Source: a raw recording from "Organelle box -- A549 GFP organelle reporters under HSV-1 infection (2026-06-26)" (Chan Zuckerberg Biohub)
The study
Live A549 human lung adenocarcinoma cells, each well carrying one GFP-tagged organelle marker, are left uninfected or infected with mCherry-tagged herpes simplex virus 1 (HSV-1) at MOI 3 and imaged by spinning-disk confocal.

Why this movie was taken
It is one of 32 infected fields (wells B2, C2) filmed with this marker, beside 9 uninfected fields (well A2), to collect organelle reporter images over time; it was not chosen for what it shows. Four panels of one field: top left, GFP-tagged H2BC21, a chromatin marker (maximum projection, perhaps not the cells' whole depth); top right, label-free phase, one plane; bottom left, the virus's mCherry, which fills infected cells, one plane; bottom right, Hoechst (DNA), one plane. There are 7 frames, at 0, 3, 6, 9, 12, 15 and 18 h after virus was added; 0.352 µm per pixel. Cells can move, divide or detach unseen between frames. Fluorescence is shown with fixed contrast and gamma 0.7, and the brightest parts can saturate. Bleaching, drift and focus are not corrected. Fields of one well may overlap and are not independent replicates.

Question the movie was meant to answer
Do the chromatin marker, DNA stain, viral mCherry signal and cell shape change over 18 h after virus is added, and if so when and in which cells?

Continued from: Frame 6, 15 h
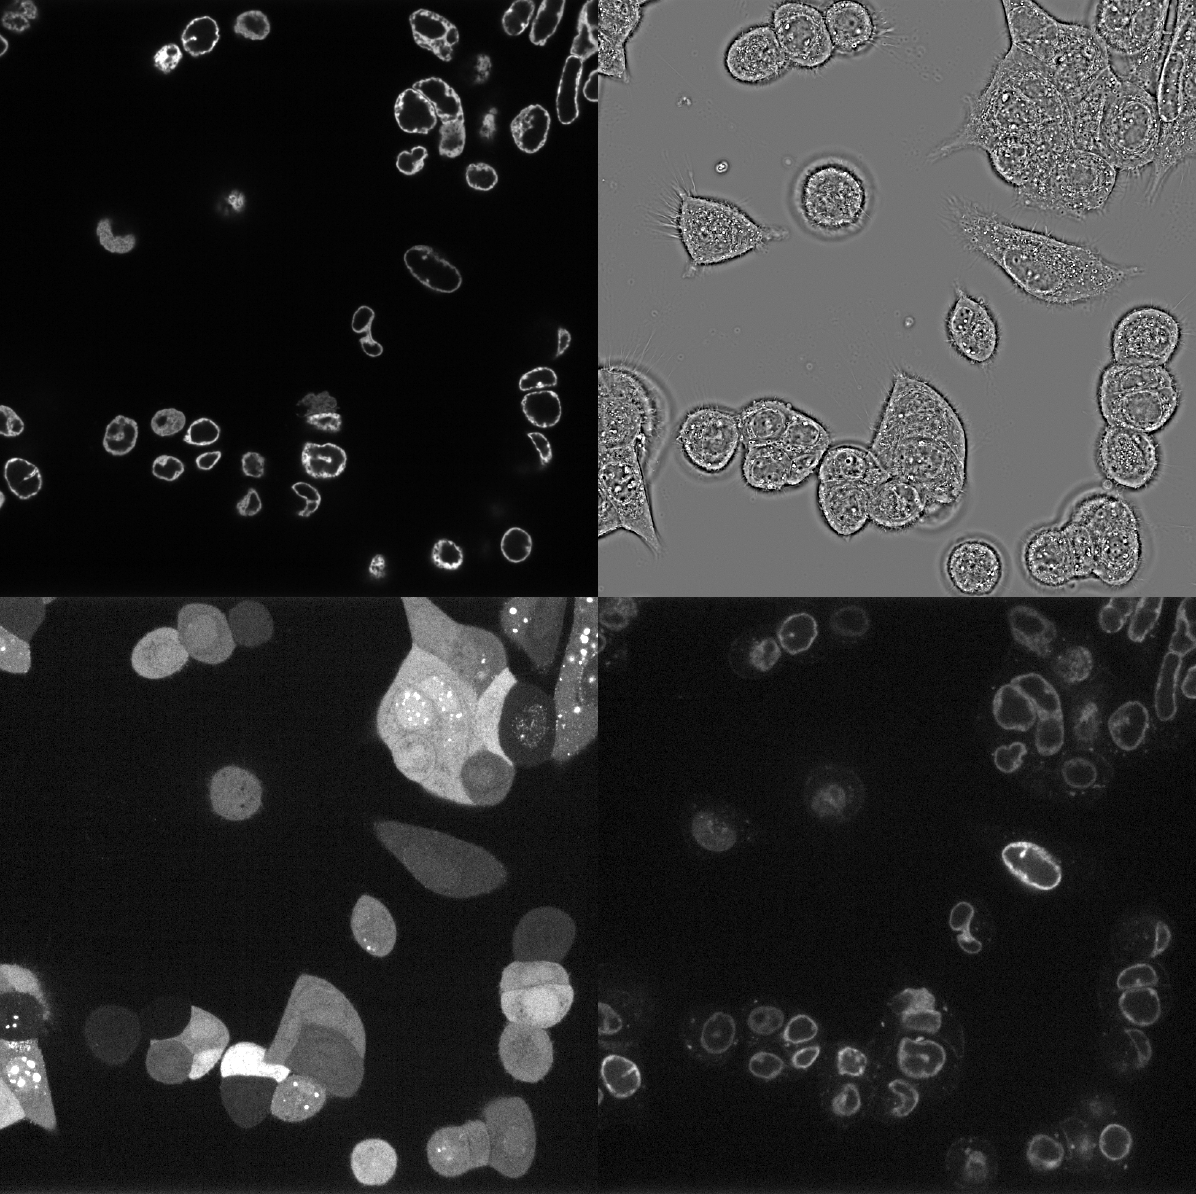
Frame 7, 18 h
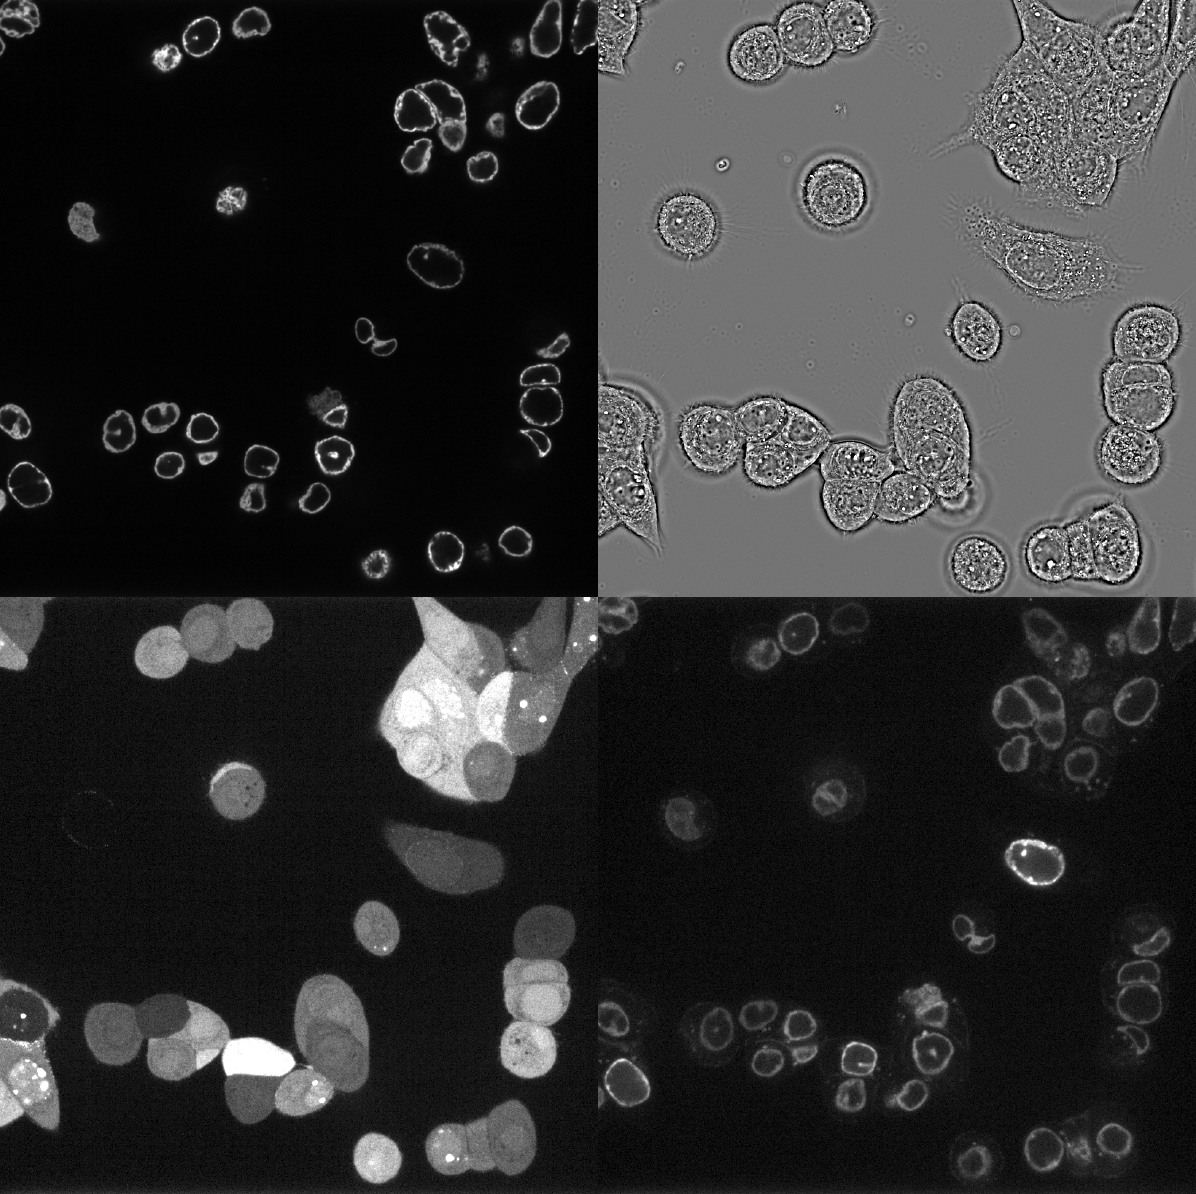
By 18 h nearly every cell in view carries mCherry and most nuclei are hollow, so infection is finishing its spread through the late starters. The top cell of the cluster left of the central island, only barely positive and largely filled at 15 h, now has clearer mCherry and an open nucleus. The third upper-edge cell has brightened strongly to match its neighbours while its thick H2B rim thinned, so cells that start at different times converge on the same state.

In the upper-right cell with fine nuclear puncta, two large foci now lie over the nucleus and its cytoplasm has filled. The puncta probably merged, although turnover between frames is possible. Nearby, mCherry now fills nuclei that had discrete spots, suggesting continued nuclear accumulation, although signal there is near saturation and could hide spots.

The central island's pointed cell has rounded. The left open-area cell has too, but its chromatin remains a filled crescent and its interior dark; only a broken, beaded mCherry outline marks its edge. That looks like material stuck to its surface, perhaps virus or debris shed by infected neighbours, so its own infection remains unproven. Most infected cells stay intact, without obvious widespread lysis.

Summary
HSV-1 delivers its genome to the nucleus and replicates there, and these A549 cells respond by reorganising their chromatin around the spaces that form. At 0 h nuclei were mostly mottled and mCherry was at background. By 3 h some cells had rounded, and the nuclei of two touching or adjacent pairs had sharp H2B- and Hoechst-poor holes, with the first faint reporter in those same pairs. At 6 h mCherry was clear in a subset, and the holes in both pairs had enlarged and merged. Other cells followed from 9 to 18 h, some going from mottled to hollow within one 3 h interval, until nearly all were positive and most nuclei had a thin chromatin rim. Among measurable nuclei, those with an emptied H2B centre rose from none at 3 h to 3 of 32 at 6 h, 15 of 29 at 12 h and 20 of 30 at 18 h. In two uninfected fields none did: those cells stayed mostly spread and mottled and kept dividing. Expanding viral replication compartments are the likely cause, since their growth and chromatin marginalisation run together in HSV-1-infected Vero cells [PMC6832731], but nothing here marks viral DNA. The staggered onset probably reflects differences in dose, cell state or later spread, which this movie cannot separate. Most cells remained intact at 18 h.

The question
Largely answered. All four readouts change. H2B and Hoechst move together from mottled to rim-like, first suspected at 3 h, clear at 6 h and in most nuclei by 15–18 h; overall Hoechst dimming is not informative, because uninfected fields dim too. mCherry is first faintly detectable at 3 h in the two early pairs, clear at 6 h, widespread by 9–15 h and nearly universal at 18 h. Chromatin opens before clear reporter in some cells, notably the right open-area cell at 9 h, while in the early pairs and the third upper-edge cell the two appear together; no clear case of the reverse was found. Shape is least reliable: some cells round before clear mCherry, upper-right cells stay flat though strongly positive, and uninfected cells also round to divide. The left open-area cell remains unproven. Three-hour gaps and single planes limit timing and individual tracking.

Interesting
1. Nuclear mCherry forms puncta from 6 h in a few cells and later gives larger foci or a filled nucleus in upper-right cells (to 18 h). Reporter may accumulate in replication or assembly sites. I am confident of the change, but not of merging, and near-saturated nuclei could hide spots. Minute-scale imaging with ICP8 or capsid labelling would test it.

2. The rounded body in the upper open area has two nuclei at 0 h and a crescent of mCherry that is several times brighter than the rest at 6–9 h, with a sharp step between. Two apposed cells, one capping the other and expressing earlier, explain this best; the crescent leaves the imaged plane at 15 h and returns at 18 h. The beaded outline of the left open-area cell at 18 h is different, probably surface-bound virus or debris, and a similar reporter-negative cell occurs in another field of this well. Membrane labelling, z-stacks and surface glycoprotein staining would test both.

3. Touching cells differ strongly in mCherry even at 18 h: in the central island, a very bright cell adjoins a dim one, though both nuclei are open. Chromatin displacement may therefore depend little on reporter level. I am fairly sure of the contrast, less of its cause. Varying MOI, blocking secondary spread and counting genomes per nucleus would separate dose from timing.

